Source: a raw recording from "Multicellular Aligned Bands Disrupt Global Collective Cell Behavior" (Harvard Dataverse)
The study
The authors confine primary pig aortic valve interstitial cells to circular collagen islands, nominally 400 µm across, printed on soft polyacrylamide gel (about 20 kPa), and examine the behaviour of the cell group. Cell type is inferred from the paper; the files are unlabelled.

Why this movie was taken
It is one of a series following untreated islands daily in standard medium (DMEM, 10% FBS); other experiments used faster time-lapse or calcium depletion. Island 17-2 is one of two cropped from one camera field. Grey is 10x phase contrast, about 1 µm per pixel (inferred); there is no fluorescent marker. The four frames are culture days 1 to 4, at 0, 27.4, 50.8 and 80.1 h; day 1 is about 24 h after seeding. Single cells cannot be followed between frames. The island was relocated each day, so focus, contrast and position vary; the black margin is outside the camera field. Background was evened out and one fixed contrast applied. Per the paper, medium was changed every 48 h and a caspase dye (not shown) was added before imaging.
Question the movie was meant to answer (inferred from the record): how does the cell population on a confined circular island look on each of four days, and what, if anything, changes?

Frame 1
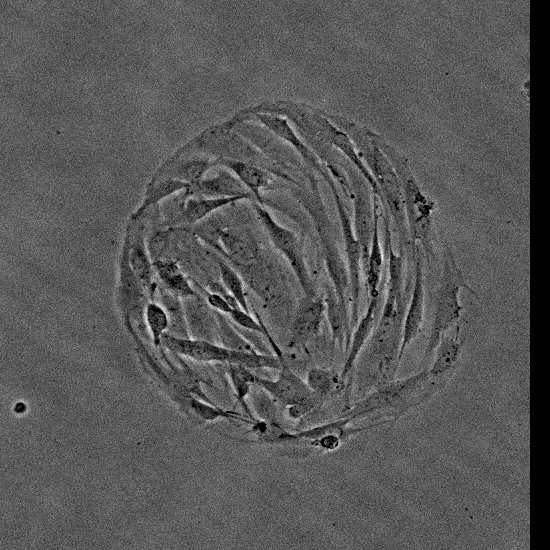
Valve interstitial cells, the fibroblast-like cells that maintain collagen in the aortic valve leaflet, have settled as a small tissue on a collagen disc. They grip the collagen through integrins and pull on it with actomyosin. The surrounding gel offers almost no adhesion, so the population cannot spread outward, and cells that divide must share the same area. In other confined fibroblast-like layers, cells align with their neighbours and along the boundary, and tension passes through cell contacts to the rim. Daily imaging asks whether such a group stays stable, crowds, rearranges or loses cells.

About a day after seeding, the cells have attached, spread and covered nearly the whole disc. On one flank, long spindle cells lie side by side in sweeping arcs, while the opposite half mixes short spindles in several directions with broad, very flat cells. Cells at the rim bend along the edge, showing that the adhesive border shapes them; one sends thin processes slightly past it. A few compact, rounded bodies and a dark granular cluster sit at the margin. These could be dying, dividing or loosely attached cells, or debris, and phase contrast alone cannot decide. Alignment suggests shared tension, but force is not measured here.

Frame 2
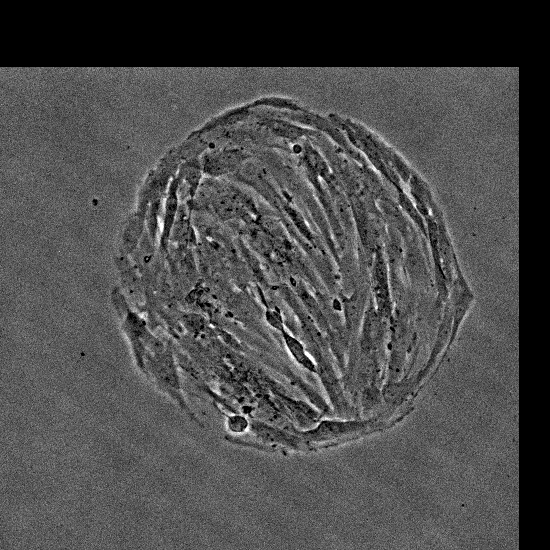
The valve cells have reorganised from a patchwork into a more aligned, probably more crowded, sheet. The half that held broad, flat cells and short spindles in mixed directions is now packed mostly with near-parallel spindles, so the order first seen on one flank extends across much of the interior. On a scale from 0 (random) to 1 (parallel), interior alignment rises from about 0.6 to nearly 0.8, although spindles still fan by some 20° from one side to the other. Elongated cells also form a darker, more continuous band along much of the rim. Division in serum probably added cells, with neighbours and the border steering their alignment, but rearrangement could also contribute, since single cells cannot be followed.

Where thin processes crossed the border, the edge now comes to a point between straighter flanks, as if tensed cells were pulling against an anchored site; uneven collagen printing could also fix it there. About a quarter of the way round the rim, by a break in its band of cells, sits a rounded, bright-haloed cell, dividing or detaching, beside a newly granular patch that suggests stress or debris. Some loss is possible, but the sheet still covers nearly the whole disc.

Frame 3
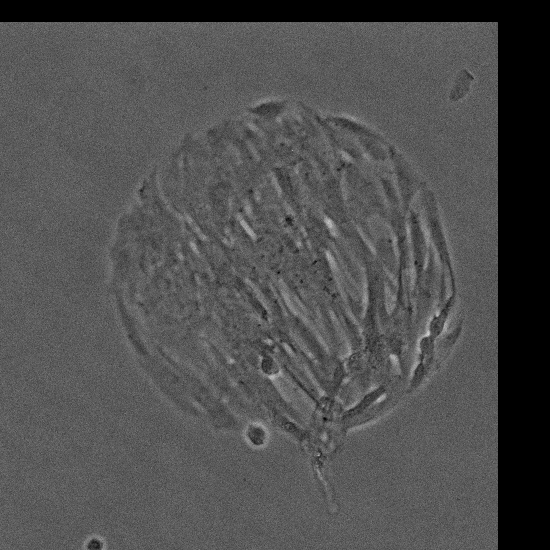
The valve cells still cover most of the disc, and the interior and rim are now behaving differently. The interior spindles have become at least as parallel as before, with the two sides only about 8° apart. The rim, by contrast, has lost part of its edge-following order, most clearly where spindles meet the border end-on. Spindles that already converged on one such stretch now run into a compact knot of overlapping cells. From it a thin, cell-like strand reaches about 60 µm past the border, where the gel offers little adhesion. Actomyosin pulling along the aligned cells has probably drawn neighbours together at this focus, with cell contacts holding the knot while collagen grip weakens locally; tension is not measured. Crowding by division could also pile cells up, and the strand may be a dangling cell or remnant rather than a migrating one.

Nearby, cells along the rim have become narrow, beaded and bright-edged, suggesting retraction or weaker spreading. One rounded cell lies within the sheet. Another sits in a dip of the margin, within about 30 µm of where a rounded cell sat at 27 h. Mitotic rounding usually lasts only an hour or so, so one division cannot span both days; a lingering, dying or loosely held cell would fit, but so would two different cells. The former pointed corner is blunter, so any pull there has eased. Softer focus makes the apparent smoothing of the opposite half unreliable.

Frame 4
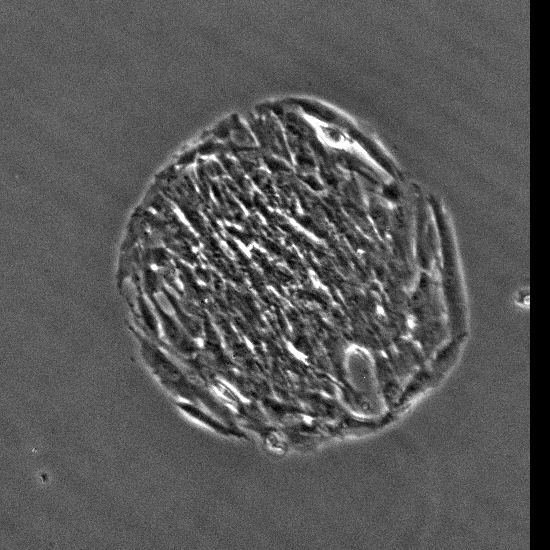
The valve cells have a nearly continuous rim again at the site that was knotted at about 51 h, and the sheet still covers nearly the whole disc. The knot and its protruding strand are gone. The knotted cells may have respread, or they may have detached and been washed off at a medium change, with neighbours filling in; a one-day gap cannot tell these apart.

Interior spindles no longer fan toward that focus. Most of that fan had already flattened by 51 h; the new change is that both sides share one diagonal, turned roughly 12° from the earlier axis. Long, smooth cells wrap the flanks that lie alongside this diagonal, including where beaded cells sat, while spindles meet the border end-on at parts of the rim near its ends. The interior now looks dense and high in relief. Continued division could have packed it, but so could contraction that shortens and thickens the sheet: another untreated island of this series looks similarly dense at this time and has torn in from two sides. Sharper contrast exaggerates the effect, so the restored rim does not show that tension has relaxed.

Repair is not complete. A smooth oval patch has appeared inside the rim, about 60 µm from the former knot's centre and near one end of the diagonal. It is smoother than almost all of the interior and close to the bare gel in brightness, so a gap is somewhat more likely than a very flat cell. A notch separates two rim cells, and a compact body sits on the same stretch of margin as the earlier rounded ones. Net cell gain or loss and tension remain unmeasured.

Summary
Valve interstitial cells on this collagen island behave as a small confined tissue. They grip the disc, align with neighbours and bend along an edge they can barely cross. In such cells, actomyosin tension normally passes through contacts and adhesions; force was not measured here.

At 0 h (culture day 1) the cells already covered nearly the whole disc, with aligned spindles on one flank and flat or mixed-direction cells on the other. By 27 h near-parallel spindles filled much of the interior and rim cells formed a more continuous band, probably through division and contact guidance. At about 51 h (labelled 53 h) the interior was at least as parallel, but spindles ran into a rim knot with a strand projecting about 60 µm past the border, while nearby rim cells were narrow and beaded, suggesting local retraction. By 80 h knot and strand were gone, the rim was nearly continuous and the interior looked dense along one diagonal. A smooth patch about 60 µm from the former knot leaves full repair uncertain.

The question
The movie answers this partly. The population keeps nearly the whole disc covered on all four days, without general collapse or detachment. What changes is its organisation. On a scale from 0 (random) to 1 (parallel), interior alignment goes from about 0.6 to 0.76, 0.82 and 0.86, so most of the gain comes in the first day. Edge-following by rim cells weakens at 51 h and only partly returns by 80 h. The denser look could mean more cells or a contracted, thicker sheet; focus and contrast differ, so neither is measured. A rounded or compact body sits at about the same stretch of margin on several days and could be dying, loosely held or different cells each time. Daily frames do not show how the knot resolved.

Three other untreated islands set this one in context. All three end with more parallel interiors than they began with. One lost about a fifth of its covered area by 80 h, with spindles pulled back from two sides; another opened notches in its rim; the third stayed covered. Intact cover at 80 h is therefore not universal, and does not establish lasting stability here.

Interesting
1. Weak sites tend to lie near the ends of the aligned spindles. The knot at 51 h and the oval at 80 h do so here, and so do the gaps in the two islands that opened. Pulling along the spindles may load the rim where they meet it end-on; aggregation of valve cells has been linked to local contraction from raised cytoskeletal tension [PMC10778193]. Moderately sure of the pattern, from few islands; unsure of the cause. Test: map orientation and traction across many islands with hourly imaging, with and without mild myosin inhibition.

2. The sharp-edged, smooth oval at 80 h is probably a gap: it is smoother than almost all of the interior and close to the bare gel in brightness. A very flat cell remains possible. Fairly sure it is a distinct patch, less sure which. Test: stain membrane, actin, nuclei and collagen, and watch whether it closes or grows.

3. Rim cells follow the border most completely at 0 and 27 h; at 51 and 80 h they do so mainly on the flanks alongside the diagonal. The edge band may act as a contractile cable, and its loss near the ends of the diagonal may leave the sheet easier to pull in. Confident in the pattern, speculative on function. Test: stain alpha-smooth muscle actin and phosphorylated myosin, then laser-cut the rim and measure recoil.

